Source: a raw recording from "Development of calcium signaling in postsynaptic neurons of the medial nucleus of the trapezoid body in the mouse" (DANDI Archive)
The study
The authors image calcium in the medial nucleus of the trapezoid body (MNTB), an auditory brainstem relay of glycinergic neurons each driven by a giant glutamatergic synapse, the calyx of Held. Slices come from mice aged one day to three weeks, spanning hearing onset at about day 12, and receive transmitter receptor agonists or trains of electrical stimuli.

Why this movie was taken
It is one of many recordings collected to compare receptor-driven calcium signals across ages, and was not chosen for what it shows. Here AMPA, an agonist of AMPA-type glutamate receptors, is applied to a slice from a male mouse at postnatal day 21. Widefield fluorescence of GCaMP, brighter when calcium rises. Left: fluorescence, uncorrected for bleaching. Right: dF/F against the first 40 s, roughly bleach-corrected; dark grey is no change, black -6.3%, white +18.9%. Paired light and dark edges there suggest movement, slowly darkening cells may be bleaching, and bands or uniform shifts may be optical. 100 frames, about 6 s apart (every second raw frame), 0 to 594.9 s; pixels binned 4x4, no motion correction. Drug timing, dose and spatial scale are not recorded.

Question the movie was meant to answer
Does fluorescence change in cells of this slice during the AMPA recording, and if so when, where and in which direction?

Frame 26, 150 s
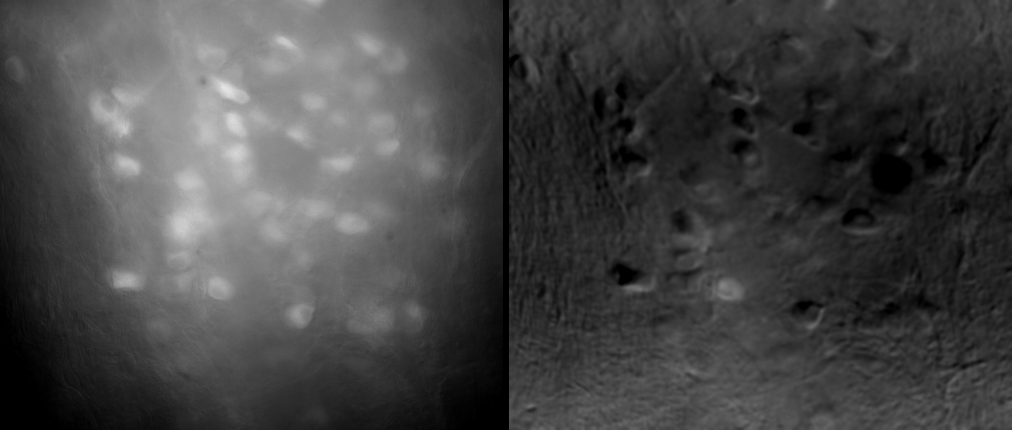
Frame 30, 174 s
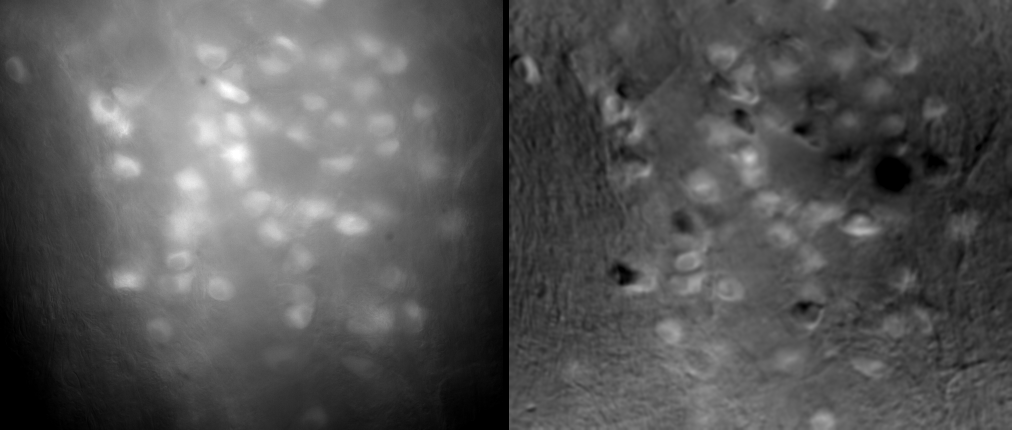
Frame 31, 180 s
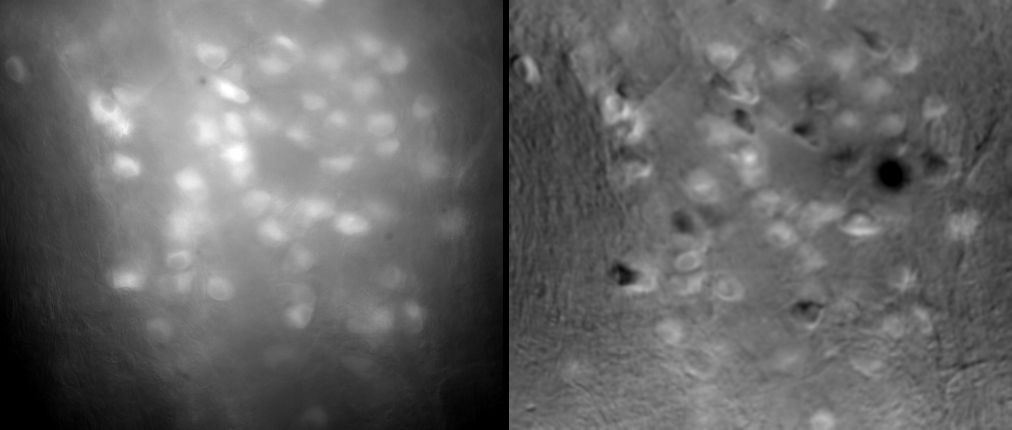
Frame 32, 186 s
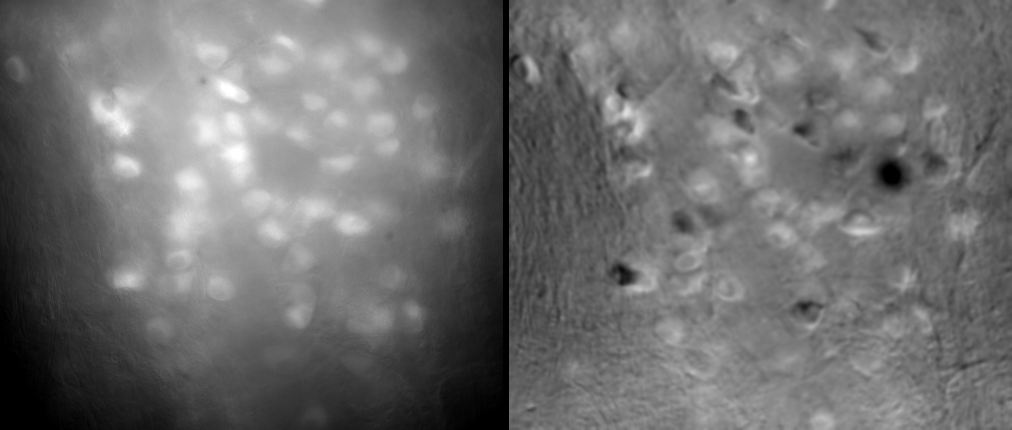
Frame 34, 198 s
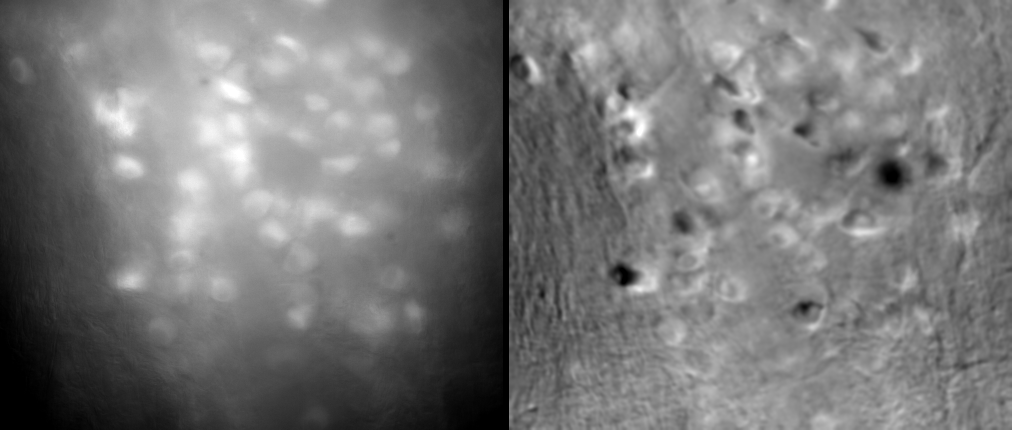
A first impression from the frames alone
A lone neuron raises calcium about a minute early, then falls through the population response. Seen: the soma brightens as a whole from about 108-114 s, is strongest near 132-138 s and is already declining at 150 s. While about forty neighbours rise at 168-180 s it returns toward its own baseline. Inference: it could have met the drug first and desensitized, it could have fired spontaneously and entered a refractory or calcium-inactivated state, or it could be a stressed cell losing calcium control. Its failure to rise a second time is the informative part, since an independent spontaneous event in a healthy cell should not stop AMPA from driving it.

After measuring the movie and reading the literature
One neuron's calcium rises before its neighbours'
In a brain slice given AMPA, one neuron of 42 measured brightened slowly about 50 seconds before the rest and was fading when most of them lit up together; why it rose early, and whether it truly failed to respond to the drug, cannot be told from one cell.

The tests that would settle the cause, an AMPA-receptor blocker, a second application, a viability stain and the drug timing, do not exist for this recording. What follows separates what is seen from what is inferred.

Seen: most MNTB neurons in this slice from a 21-day-old mouse brighten together, all 29-32 clear responders reaching half-rise within 165-177 s. One soma of 42 did not wait. It began to brighten at about 105 s, peaked at 138 s and was half decayed by about 180 s. Its early rise is 4.65% of total fluorescence against at most 0.68% in the 41 others. The glow fills the cell, the radius does not change through the peak, and the 10 nearest somata are flat. Focus drift, flicker, frame skipping or pixel binning would not produce that.

Also seen: when the others stepped up by 2-3%, this cell kept falling. Its step against its own decay is -0.03 to +0.69% with a straight line and -0.49 to +0.16% with an exponential. But it was not back at baseline; its level at 180-198 s sat in the middle of the other somata, and at 216-246 s it lay 0.3-2.0% above the extrapolated decay. A hidden or late AMPA response is therefore not excluded, especially with out-of-focus light rising around it. Lacking a step is not unique: 7-10 of 41 neighbours show none before trend correction, though only 2-7 after it. This correction weakens my argument that non-responders are common, and I no longer lean on it.

Inferred: I favour a slow event independent of the drug front (about 50%). Population onsets near 168-174 s in two other AMPA slices, and no lone early cell in three, suggest 105 s was before the drug acted. One soma abruptly lost its fluorescence at about 54 s, so damage is plausible. Early drug contact followed by adaptation keeps about 28%. A P21 slice has 14 leading cells, but only 8 of them fall as later cells rise, and the source paper, citing earlier work, says receptor desensitization is absent by P16-18.

The paper pools 8-12 cells per slice and, in the passages read, does not discuss single-cell timing under AMPA. A leading minority is published for hippocampal GABAergic neurons, and unresponsive injured neurons for cortex. What remains is one real, unexplained event in one neuron of one slice.

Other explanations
1. The cell met AMPA first or was more sensitive, then desensitized or adapted (about 28%). For: step clearly below the neighbour median; leading cells exist in rec_16244212; a leading minority of GABAergic cells is published in hippocampus. Against: a 55 s lead with no intermediate cells; near neighbours flat; leaders in rec_16244212 do not fade consistently, 8 of 14. The source paper, citing earlier work, says AMPA receptor desensitization is absent by P16-18 in these cells.

2. Stressed or dying cell losing calcium control (about 17%; separated here from a healthy spontaneous event only by degree). For: another cell vanishes at about 54 s; calcium-loaded injured neurons do not respond to agonist in cortical slices. Against: those are tonically bright, whereas this one starts dim and partly recovers.

3. Drift or a deeper cell coming into focus (about 4%). Against: about 1 px displacement up to the peak; half-max radius 12.0, 11.9, 11.9 px through the peak; neighbours flat. After 150 s the radius grows to 12.6-13.2 px, so focus or swelling could contribute to the decay phase and to the missing step, though not to the rise.

4. Flicker, banding or display scaling (about 1%). Against: survives local background subtraction and appears in both panels.

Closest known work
Nearest: PMC12839610 (opened, passages): hippocampal culture and adult rat slice; a minority of GABAergic neurons with calcium-permeable kainate/AMPA receptors raise calcium about 40-80 s before the rest. Same: a minority leads under a global stimulus, by a similar lag. Differs: domoic acid or KCl, mixed cell types, an inhibitory mechanism tested with blockers. Left as new here: one such event in an MNTB neuron in a GlyT2-Cre GCaMP slice, with no clear second step. It is one cell and the cause is untested.

PMC11232372 (opened, passages): trauma-injured, calcium-loaded cortical neurons did not respond to NMDA puffs or 4-AP (39 neurons). Same: an abnormal-calcium cell fails to join the population. Differs: tonically bright, cortex.

PMC3490774 (opened, passages): spinal slices, bath glutamate, transients about 27 s to peak and 112 s decay. Same: slow transient. Differs: no lone early cell in the passages read.

PMC13679670 (opened, passages): the source; same preparation and drug, averages reported.

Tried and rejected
Focus and drift as the cause of the rise: rejected. Flicker or banding: rejected. Background choice: four variants agree on the rise and on the absence of a clear step, but not on the later residual. Drug front crossing the field: all 29-32 responders lie within 165-177 s. Other solo events in this movie: none; other top hits fall at or after population onset. My own earlier statement that about a fifth of neighbours fail to step used an uncorrected measure; corrected for each cell's trend it is 2-7 of 41, so I withdrew it as a main argument. The first automated blob list included neuropil, so counts use 42 hand-listed somata. The detector finds both the target and the population step.

Data handling: the file holds every second raw frame (6 s steps) and 4x4 binned pixels, with 8-bit display scaling. This cannot create a smooth rise over several frames in one soma, but it hides spikes, so a burst cannot be told from a plateau. Widefield light from other depths raises the local background at 168-210 s and makes a small step in this cell uncertain. The right panel's linear bleaching correction was not used for the traces. Not available: full frame rate, antagonist, repeat application, drug timing.

